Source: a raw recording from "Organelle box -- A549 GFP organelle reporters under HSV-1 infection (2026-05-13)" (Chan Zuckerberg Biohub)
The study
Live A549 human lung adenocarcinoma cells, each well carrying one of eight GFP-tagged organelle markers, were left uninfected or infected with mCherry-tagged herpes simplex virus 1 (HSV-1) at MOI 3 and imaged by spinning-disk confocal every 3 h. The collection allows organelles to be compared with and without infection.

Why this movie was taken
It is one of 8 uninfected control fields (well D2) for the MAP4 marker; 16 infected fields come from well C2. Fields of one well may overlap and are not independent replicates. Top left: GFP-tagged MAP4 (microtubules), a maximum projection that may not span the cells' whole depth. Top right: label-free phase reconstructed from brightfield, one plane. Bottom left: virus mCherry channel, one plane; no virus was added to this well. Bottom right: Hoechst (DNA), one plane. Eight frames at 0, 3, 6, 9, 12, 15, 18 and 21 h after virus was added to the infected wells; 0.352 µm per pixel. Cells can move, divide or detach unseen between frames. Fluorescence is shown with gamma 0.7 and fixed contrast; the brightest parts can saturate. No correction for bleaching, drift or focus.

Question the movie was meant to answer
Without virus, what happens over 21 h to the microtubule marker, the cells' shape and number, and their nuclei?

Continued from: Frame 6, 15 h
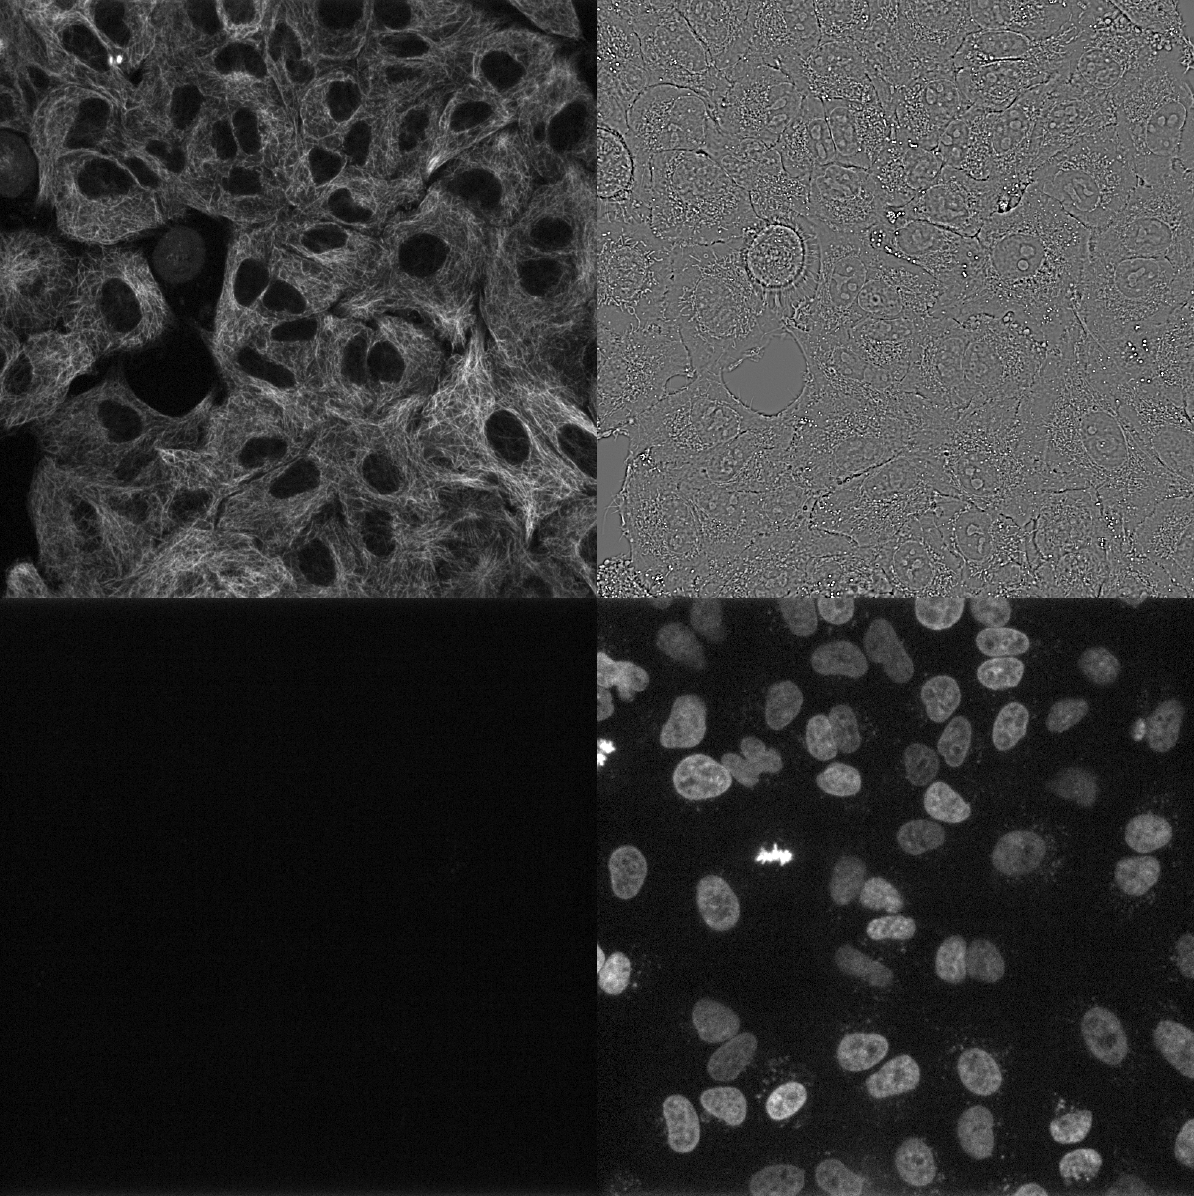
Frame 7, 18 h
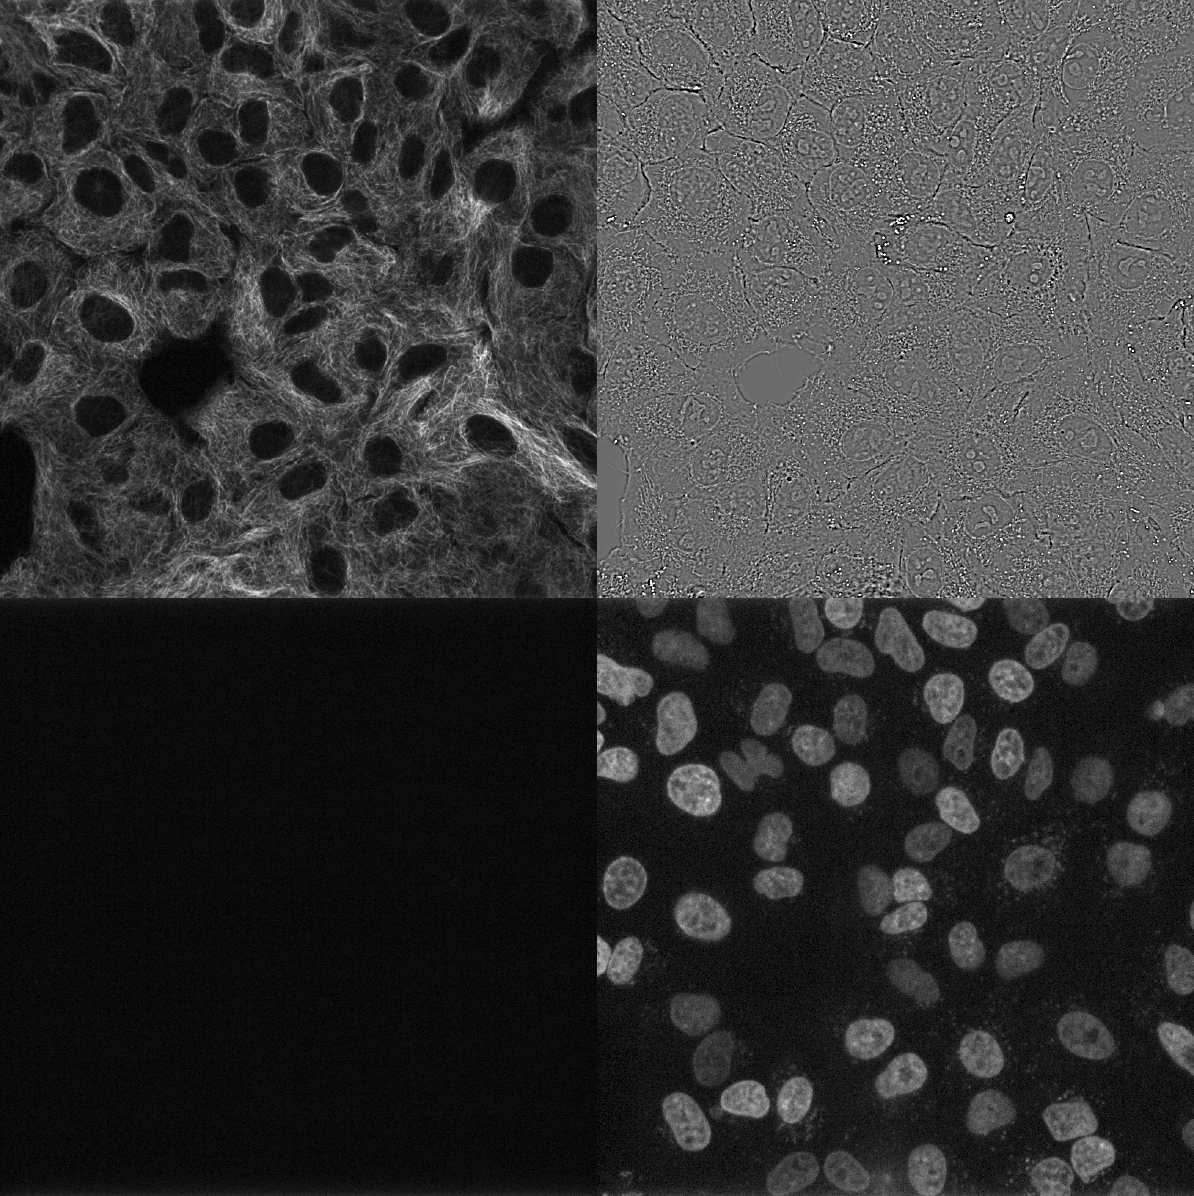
Division has slackened. The two caught mitoses have resolved, and the field again holds no clear mitotic figure, as at 3 h. The metaphase cell at the gap has become two smooth-edged nuclei, each inside a MAP4 mesh, and its daughters have respread over the space where it stood rounded. The condensed cell at the left edge has likewise returned to interphase; one daughter nucleus is clear, while the other is probably cut by the field edge. The paired MAP4 spots at upper left are gone, consistent with abscission, and the lumpy lower-right pair has mostly smoothed.

Beyond these two, no new nuclear pair is clear, against about five completed divisions in each of the two previous intervals. With so few events the lull may be chance, since a short mitosis is easily missed at 3 h sampling, or it may be the early effect of crowding now that almost no bare substrate remains.

The layer is still moving: several close nuclear pairs have separated, and the central gap has shrunk. The multilobed nucleus and probable micronucleus persist, so their cells remain viable. The virus channel stays empty.

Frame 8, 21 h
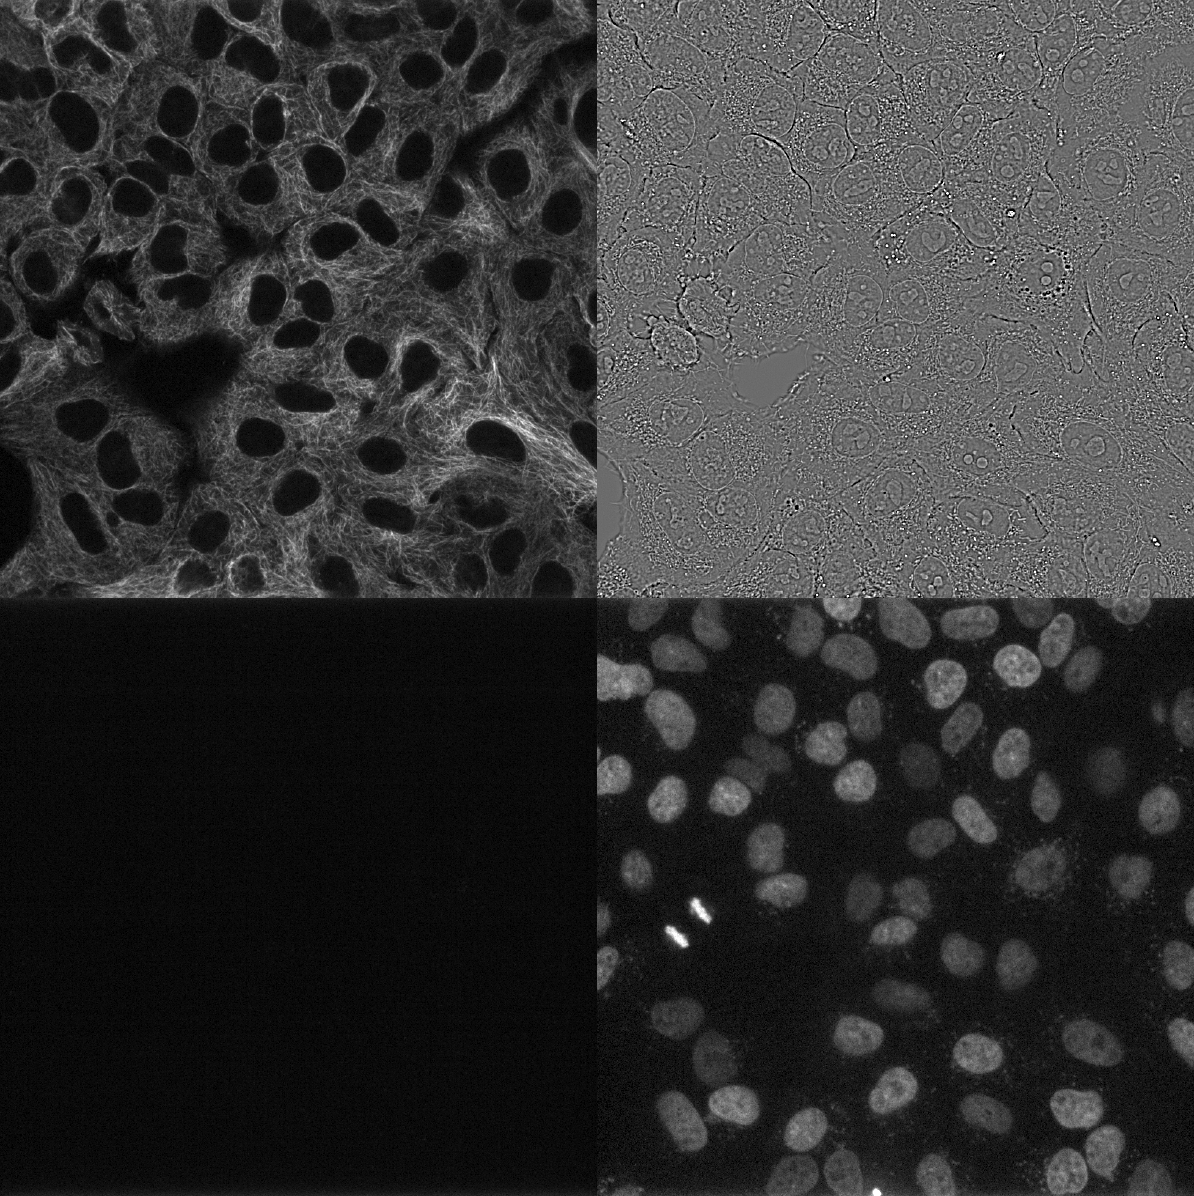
The culture is still dividing, so the lull at 18 h was not a full growth arrest, although the pace may have slowed. A cell beside the central gap, whose nucleus was large and bright at 18 h, is now in late anaphase or telophase. Two compact, parallel chromosome plates lie in paired, rounded cell bodies, so cytokinesis is well under way. Its MAP4 is filamentous in both halves, unlike the diffuse metaphases, which fits microtubule rebinding as mitotic phosphorylation falls. Another large, bright nucleus nearby has become two smaller ones within MAP4 meshes, and a third cell at the left has probably divided too, with one nucleus cut by the field edge. Compact DNA cut by the lower edge could be mitotic or dying.

MAP4 filaments veil fewer nuclei, so the earlier veiling was probably partly focus or overlap. The bare patch in the central gap is slightly smaller, but the MAP4-free area around it has grown by nearly half and new dark strips flank the dividing cell. Thin, microtubule-poor cell margins therefore cover part of that space, perhaps because the dividing cell has rounded and its neighbours' microtubules have drawn back. The multilobed nucleus and probable micronucleus persist.

Over 21 h, uninfected cells proliferated into a nearly continuous layer, dismantling and rebuilding their microtubules at each division caught, with little visible death. The virus channel stayed empty.

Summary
Uninfected A549 cells grew from separate islands into a nearly continuous layer over 21 h: bare substrate fell from about 17% of the field to under 1% by 15 h. In interphase, MAP4 marks a dense microtubule mesh around each nucleus, which in most epithelial cells supports shape, organelle position and transport. At division, cells round up, lose the mesh and condense their DNA, as at 0, 6, 9, 12 and 15 h. By the next frame such cells were usually two respread neighbours, each with a rebuilt mesh. Bright paired MAP4 spots between or near daughters at 9 and 15 h, lost later, were probably midbody bundles.

Divisions finished or were caught throughout. By nuclear pairs, about two were complete by 3 h and three more by 6 h, then five or six in each interval to 15 h, and about two per interval after that. No clear mitotic figure was caught at 3 or 18 h, and an anaphase or telophase pair was caught at 21 h. The later fall coincides with closure of the layer, so crowding may slow division, but the numbers are too small to exclude chance. Daughters and neighbours spread into the central gap, which shrank but stayed open. Death was limited to occasional clumped or fragmented DNA near the lower edge.

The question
The movie answers this partly, and well for the main trends. Interphase microtubules stay filamentous and perinuclear throughout, and the mesh is lost only in dividing cells (metaphases at 0, 6, 9, 12, 15 h) and returns as they separate (6 and 21 h). Cells become more closely packed and less bounded by free edges. Nuclei, including those cut by the field edge, rise from roughly 45 to roughly 70; division drives much of this, but cells entering the field could add. Nuclei mostly remain smooth ovals, with a few lobed ones. The virus channel stays empty. Median MAP4 signal falls by about a fifth, much as in another control field of this well, but bleaching, cell shape and focus could cause it. Exact division rates, true MAP4 amounts and Hoechst dimming cannot be settled, given 3 h sampling, bleaching, dye dilution and focus. This is one field of one well.

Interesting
1. MAP4 looks dim and diffuse in metaphase, with only a small spindle-like focus at 0 and 12 h, but filamentous in separating cells at 6 and 21 h. Phosphorylation can detach MAP4 from microtubules [PMC6743305], and Cdk1 is reported to reduce its stabilising ability [PMC5778756]; rounded cells may also rise above the imaged depth. Moderately sure of the pattern, unsure of the cause. Test with full-depth stacks every few minutes, tubulin co-labelling and phosphosite mutants.

2. Two nuclear abnormalities seem to arise differently. A daughter of the 0 h mitosis had a smooth nucleus at 3 h that became indented, then multilobed by 12 h with little change in Hoechst signal, which suggests interphase reshaping, though overlapping nuclei could mimic lobes. A daughter of the right-hand 6 h metaphase had a nuclear tail at 9 h and a separate DNA body from 12 to 21 h, probably a micronucleus from a missegregated chromosome. Fairly sure of both lineages, unsure of the causes. Test with faster histone imaging and lamin and centromere staining.

3. Small Hoechst dots surround some nuclei, clearest from 12 h, and also appear in another control field of this well. They could be mitochondrial DNA, dye in lysosomes, or mycoplasma. Fairly sure they are real, unsure of their identity. Test with mitochondrial and lysosomal markers, a mycoplasma PCR and a dye-dose comparison.

